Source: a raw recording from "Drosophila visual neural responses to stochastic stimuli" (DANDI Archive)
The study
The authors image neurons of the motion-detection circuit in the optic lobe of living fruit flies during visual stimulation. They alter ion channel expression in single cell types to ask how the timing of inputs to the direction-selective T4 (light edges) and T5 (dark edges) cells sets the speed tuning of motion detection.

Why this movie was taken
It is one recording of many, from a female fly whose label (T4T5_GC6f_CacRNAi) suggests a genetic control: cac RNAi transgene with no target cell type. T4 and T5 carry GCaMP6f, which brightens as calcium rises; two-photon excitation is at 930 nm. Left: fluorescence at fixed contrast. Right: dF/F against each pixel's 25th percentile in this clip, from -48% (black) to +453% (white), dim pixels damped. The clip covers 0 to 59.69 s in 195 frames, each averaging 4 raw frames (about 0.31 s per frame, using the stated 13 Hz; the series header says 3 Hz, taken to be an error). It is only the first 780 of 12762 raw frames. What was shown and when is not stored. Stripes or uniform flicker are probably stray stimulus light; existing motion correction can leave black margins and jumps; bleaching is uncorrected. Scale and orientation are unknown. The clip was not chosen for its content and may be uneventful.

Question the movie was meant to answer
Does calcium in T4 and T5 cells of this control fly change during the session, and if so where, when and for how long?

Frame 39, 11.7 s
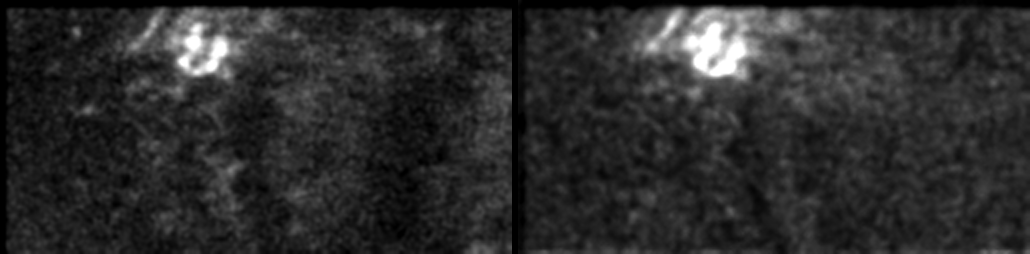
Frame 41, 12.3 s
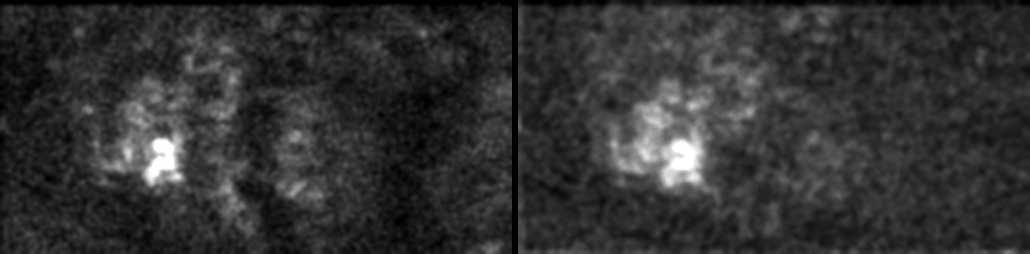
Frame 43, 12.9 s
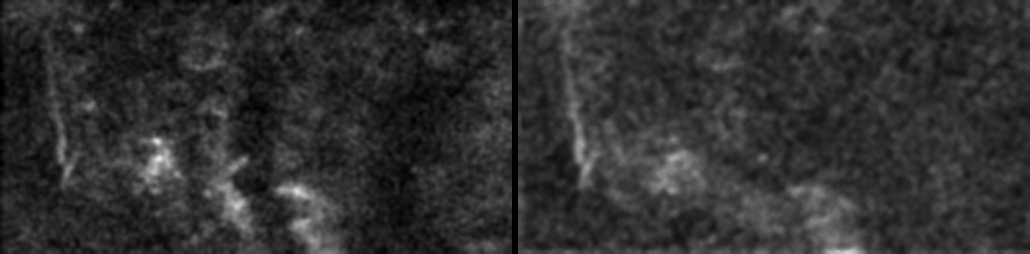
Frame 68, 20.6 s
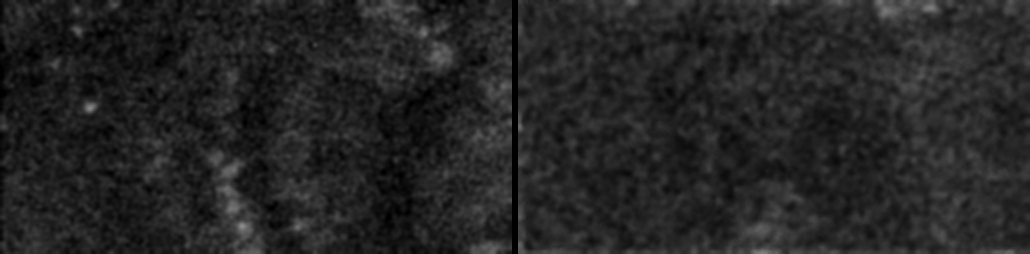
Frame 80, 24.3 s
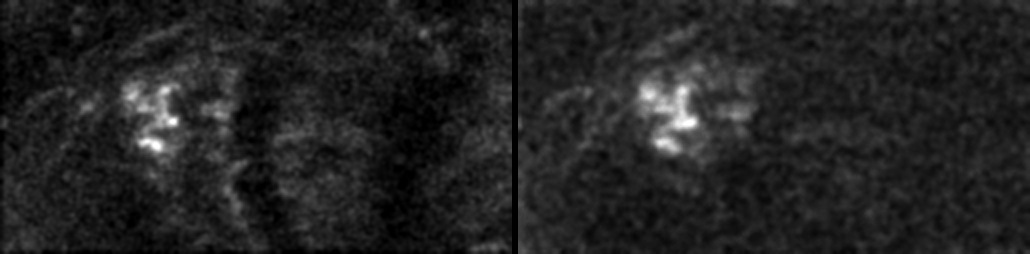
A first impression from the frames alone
The order of background light change and calcium burst flips together with the sweep direction. Seen: the diffuse light starts to change about 2.8 s before the first burst (8.6 then 11.4 s) and about 2.8 s before the second (20.6 then 23.4 s). It changes at about the strong onset of the third (33.2 s) and about 2.5 s after the start of the fourth (45.5 then 48 s). Inference: if an edge crosses the screen and most stray light comes from one side, a forward edge changes the light before reaching the imaged receptive fields and a backward edge does so afterwards. The lag is therefore a second sign of edge reversal, independent of the spatial order of recruitment, and it argues that the cells respond to a local edge and not to overall brightness.

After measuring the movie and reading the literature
Screen glow and cell firing swap order, unevenly
In this fly, leaked screen light is half changed before the motion cells fire on two early sweeps and after they fire on two later sweeps that light the cells in reverse order, but only the dark-edge half of that swap repeats in other flies (3 of 5), so the glow is not a dependable sign of direction.

The test named by the reader, whether lag predicts direction in later cycles, cannot be run: the clip holds one full cycle and there is no stimulus log. I tested other flies instead, and the general claim failed: both edge pairs flip together in 0 of 5 other movies.

What is secure is the reversal of recruitment. T4 and T5 terminals form a map of visual space. In main, activity runs down the picture in events 1 and 2 and up it in 3 and 4. Peak times of the same blocks have near-constant sums between early and late events, and 4 of 4 such pairs are negatively correlated; over six movies it is 21 of 22, one near zero. Shuffles were beaten in 6 of 6 pairs in main, but in only 3 of 6 in rec_15983274.

The background change is also real. It adds to bright and dim tissue alike, with a left-right gradient, and keeps one schedule in six movies. Leaked screen light is the natural reading, not a demonstrated one.

The order of light and firing depends on the measure. By onset, light is never later than the median burst in main (+3.1, +3.4, 0.0, +0.9 s). By half-change after removal of calcium glow, it flips in 4 of 4 events (+1.8, +2.2, -2.2, -1.8 s). Injected light steps were recovered within about 0.3 s, so the correction can work, though that control assumes its own form of glow. Other pixels put event 3's lag near zero.

Across flies, the dark pair flips in 3 of 5 and goes against or is unclear in the two Mi1 movies, where leak is small. The bright pair flips in none. A simple one-sided leak predicts equal delays for bright and dark return sweeps; rec_15983274 and rec_15982661 show a delay for dark only. Receptive-field position probably sets much of the lag. The lag is therefore neither a general nor an independent sign of direction.

That cells follow a local edge and not overall brightness is well supported, by the reversing wave and by firing before the event 4 half-change in 6 of 6 movies. It is established behaviour. The nearest paper opened, PMC13211874, begins T4/T5 recordings with such edges; PMC6823504 subtracts bleed-through.

Processing could have moved these times somewhat. Frames average 0.31 s; smoothing and 8-bit display were applied; the display floor clips 15% of values in the darkest gap, which would delay apparent rises and hasten falls there, opposite to event 4's late fall. Motion correction shifts edges and spoils event 1 in rec_15982479. None of these readily makes a reversing wave or lags of 2 s in main. The single cycle, no log and the closed source paper remain the main limits.

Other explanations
1. Cells respond to whole-screen brightness: about 2%. Against: reversing waves and firing before the half-change in event 4 in 6 of 6 movies. For: light onset does not follow firing in main, so lag by onset cannot exclude it alone.
2. Calcium glow in the light trace sets the apparent order: about 40% for event 3 in main, 15% for event 4. Glow pulls event 3 early (injection), so it hides rather than creates a flip; but an over-correction could create one, and masks disagree.
3. Receptive-field position rather than leak side sets the lag: about 35% as the main cause across flies. For: rec_15983274 has cells firing at 8-9 s with the light, and the two Mi1 movies show no light delay yet a burst-first event 4. This also involves edge reversal.
4. Diffuse signal is tissue calcium or gain: about 5%. Against: additive, no rise with baseline. For: left-right gradient.
5. Motion: about 5% in main; it ruins event 1 in rec_15982479.

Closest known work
Nearest: PMC13211874 (passages opened). T4/T5 recordings always started with bright and dark edges moving in four directions, used to pick terminals; background subtracted. Same inferred stimulus and cells; different laboratory and edge speed, no use of leaked light.
PMC6823504 (passages opened): fly two-photon imaging, panoramic screen, 'mild bleed-through from the visual stimulus was subtracted'. Same artefact, treated as nuisance.
PMC5047565 (passages opened): topographic T4/T5 terminal maps for cardinal directions; gratings, no stray light.
PMC5582866 (abstract only): T4/T5 subtypes for four directions.
Left as new: only using the leak as a timing cue, which worked unevenly here.

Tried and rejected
Onset lags: no clean flip. Raw percentiles and dark-pixel medians: contaminated by glow. Quiet blocks: event 3 lag +0.3 s, no flip. Same-shape against mirrored light fits: not decisive, often favouring same shape. First regression: masks disagreed for event 3, and event 1 failed in rec_15982479. My earlier count of 4 of 5 for the dark pair did not survive resampling; it is 3 of 5. Recruitment exceptions: rec_15983274 events 2-4, +0.22 (27 blocks), events 1-2, -0.06; rec_15983402 events 1-4, -0.06; rec_15982661 events 3-4 are 13.8 s apart, not 12.2. Event 1 to 5 light shift 47.9-48.7 s, two at the search limit. Not run: later cycles in the remaining raw frames and any check against a stimulus log, neither available.

